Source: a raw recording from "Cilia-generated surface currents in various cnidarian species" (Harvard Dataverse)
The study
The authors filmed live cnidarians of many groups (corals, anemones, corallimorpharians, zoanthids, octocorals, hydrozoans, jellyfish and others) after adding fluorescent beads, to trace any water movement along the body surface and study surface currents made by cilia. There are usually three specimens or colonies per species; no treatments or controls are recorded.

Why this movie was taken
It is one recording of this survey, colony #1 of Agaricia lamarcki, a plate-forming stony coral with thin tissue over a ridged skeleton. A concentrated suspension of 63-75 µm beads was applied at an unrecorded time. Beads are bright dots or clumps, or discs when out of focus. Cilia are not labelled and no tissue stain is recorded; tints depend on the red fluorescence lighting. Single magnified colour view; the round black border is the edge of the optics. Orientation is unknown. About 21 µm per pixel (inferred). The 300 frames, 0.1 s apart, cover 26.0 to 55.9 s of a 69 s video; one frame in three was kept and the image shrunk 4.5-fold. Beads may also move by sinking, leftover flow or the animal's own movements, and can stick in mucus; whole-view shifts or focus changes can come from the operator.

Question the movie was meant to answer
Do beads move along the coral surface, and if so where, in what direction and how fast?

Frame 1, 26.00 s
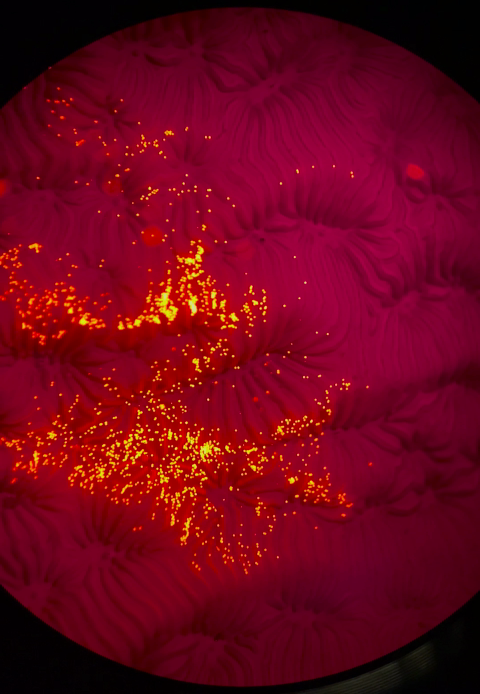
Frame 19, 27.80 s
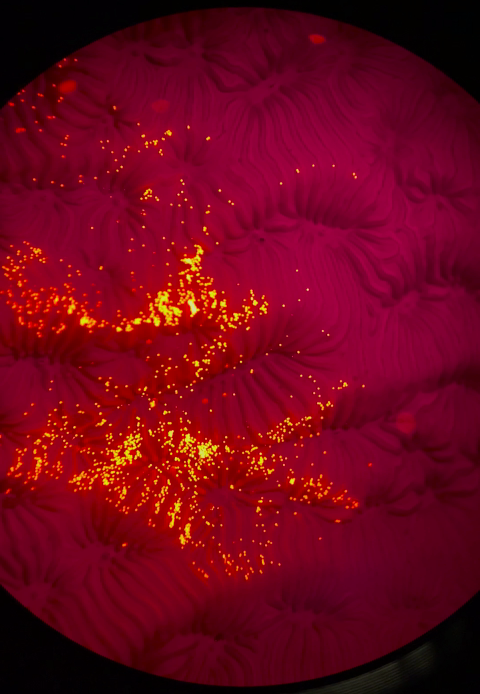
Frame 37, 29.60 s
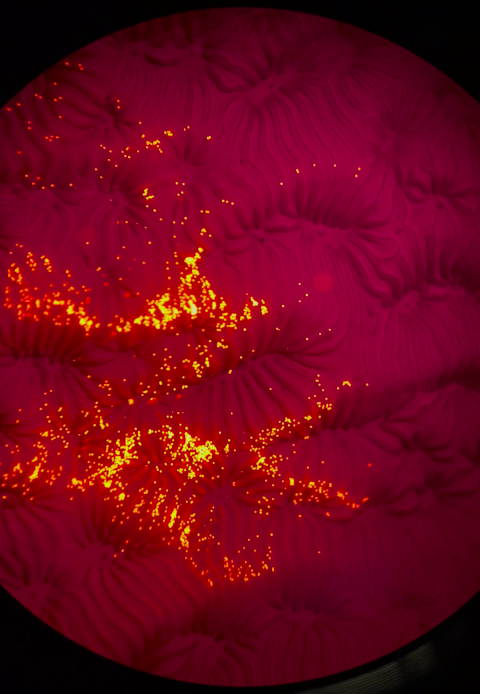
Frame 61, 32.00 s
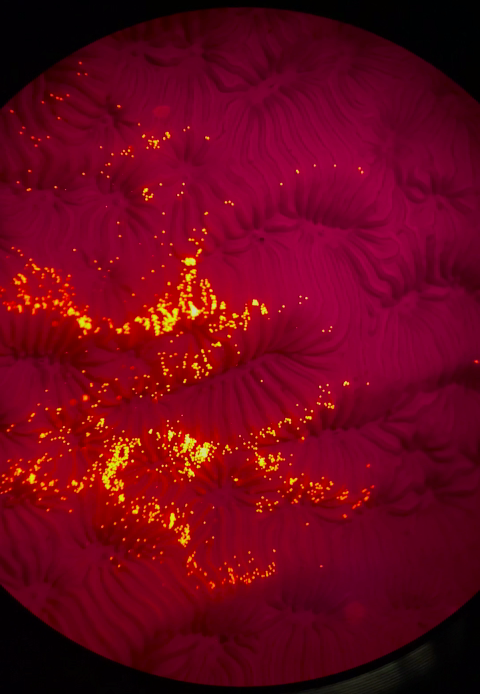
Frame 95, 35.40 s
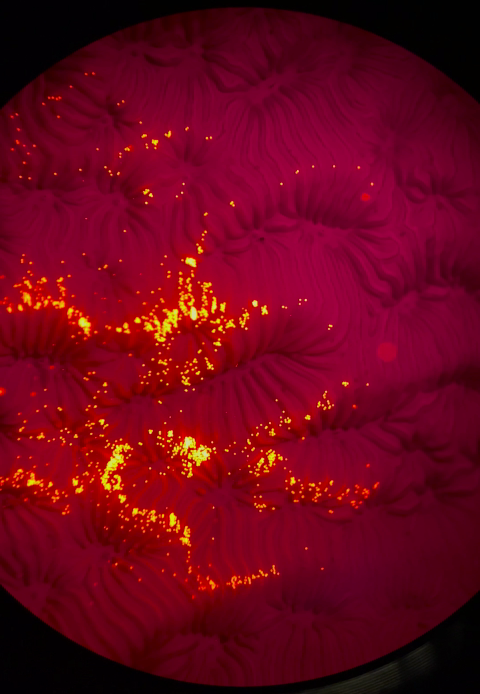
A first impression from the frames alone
One bead circles a small closed orbit throughout the clip, unaffected by the colony-wide drift reversal. Seen, from the notes' tracking: a lone bead circles a loop of about 0.5 by 0.25 mm six times in 30 s. The first lap took about 6 s and later laps about 4.5 s, and it completes another lap after most other moving beads change direction. A steady through-current cannot close such a loop. Inference: a standing local vortex, probably ciliary and fixed by the relief. The shorter period could mean the bead sank to faster streamlines or that local driving strengthened.

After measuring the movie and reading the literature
Two stuck beads circle in a coral eddy
On one plate coral, a pair of probably stuck-together beads went round the same small loop six times in half a minute, and beads on a second colony circled another fixed spot, most likely in small eddies of the kind that cilia are already known to make on corals.

The cause could not be tested: no movie with arrested cilia, a dead colony or controlled still water was available. What can be tested is the motion.

The orbit is real, for one object. In colony #1 it was found in 300 of 300 frames with no competing bead within 8 px. It makes 6.1 clockwise turns, with laps of 5.9 s falling to 4.3-4.5 s. Camera shift is at most 0.1 px, tissue beside the orbit moves at most 0.18 px, and the largest step is 2.6 px, so neither sampling nor image shift produced it. The image is a two-dimensional projection, so the plane of the loop is unknown; the clip ends with the pair at its furthest right position, so its fate is unknown.

Several details went against the first description. The object is probably a joined pair. A lap is about 0.34 by 0.24 mm; the 0.5 mm figure includes a steady slide of the orbit. The shorter period reflects both a smaller loop and faster travel.

The claimed independence from a colony-wide reversal is not established. Mean bead motion changes sign, but only 9 of 58 patches reversed and 29 kept direction. The stream just above the orbit ran rightward before and after; only flow below turned, and one lap falls after the change. That stream is not shown to drive the orbit either: lap by lap its speed and the orbit's hardly correlate (r = 0.29, six laps).

Colony #2 gives partial repetition. Fifteen of 15 track fragments turn counter-clockwise about one centre, occupied in 298 of 300 frames. Four fragments give about 4.6 s per lap in loops of 0.12-0.19 mm, and changing spacing rules out a rigid clump. None reaches three turns, so six-lap holding of one particle was seen in 1 of 2 colonies.

I favour a small persistent recirculation beside a valley current, probably driven by cilia (about 70%, inferred). A passive eddy in residual flow is the main rival (about 20%). Stated settled water and near-neutral beads favour cilia without proving them.

The source paper does not describe such an orbit in the text read; its figures were unavailable. Ciliary vortices of this size are known: 0.25-0.53 mm at about 6 s per turn in black corals, and 200-500 um in Porites, absent under arrest. What remains new is a lap-by-lap record of particle holding in one more species.

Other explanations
1. Passive eddy behind relief from residual or ambient flow: about 20%. For: defocused discs cross above the colony and mean flow shifts late; orbit speed does not track the adjacent bead stream. Against: the adjacent stream kept direction during the shift; the colony #2 centre persists. Not excluded.
2. Mucus tether or mucus-bound aggregate: about 7%. For: a stuck pair on a creeping orbit. Against: smooth closed ellipse; independent beads share a loop in colony #2.
3. Tissue or polyp movement: under 2%. Two bead-free tissue patches next to the orbit shift at most 0.18 px, against a loop of about 16 px.
4. Identity swap, camera movement, splicing or aliasing: under 1%.
5. Claim that the vortex is independent of a colony-wide reversal: not established; 9 of 58 patches reversed and the adjacent stream did not.

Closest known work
Nearest, passages opened: PMC13319206 (black corals 2026). Ciliary vortices of 0.25-0.53 mm placed by topography, about 6 s per rotation, with inhibitor experiments; comparable flows said to occur in at least five other scleractinians. Same size and period range; different order and method.
PMC7200650 (Pacherres 2020; passages opened): Porites lutea, stationary ciliary vortices 200-500 um, absent under arrest. Same size range; side-view light sheet, no particle followed lap by lap in the passages read.
PMC13111671 (source; opened): bead tracks and turning zones, no such orbit in the text read.
Shapiro et al. 2014 (PMC4169935; not open): known only through citing text.
Bouderlique et al. (Curr Biol): includes Agaricia; not found in the open collection, so it may hold similar loops.
A search on Agaricia ciliary currents gave no Agaricia paper.
LEFT AS NEW: only the lap-by-lap record of one trapped pair in A. lamarcki and the shared looping centre in the second colony.

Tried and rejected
- Identity swap, camera shift, frame repetition, aliasing: rejected.
- Tissue motion: measured beside the orbit, at most 0.18 px.
- Sinking shown by defocus: not supported.
- Speed around the ellipse as a test of flat versus vertical loop: both predict slow ends, so not used.
- Track 2812 in colony #1 (6.2 turns, r 49 um) beside a dense clump with grid-like jumps: not counted.
- Reversal as a test of independence: rejected; the neighbouring stream did not reverse, and colony #2 has no comparable late mean-flow reversal.
- Adjacent stream as the demonstrated driver: lap-wise r = 0.29, not shown.
- Rigid rotating clump in colony #2: rejected.

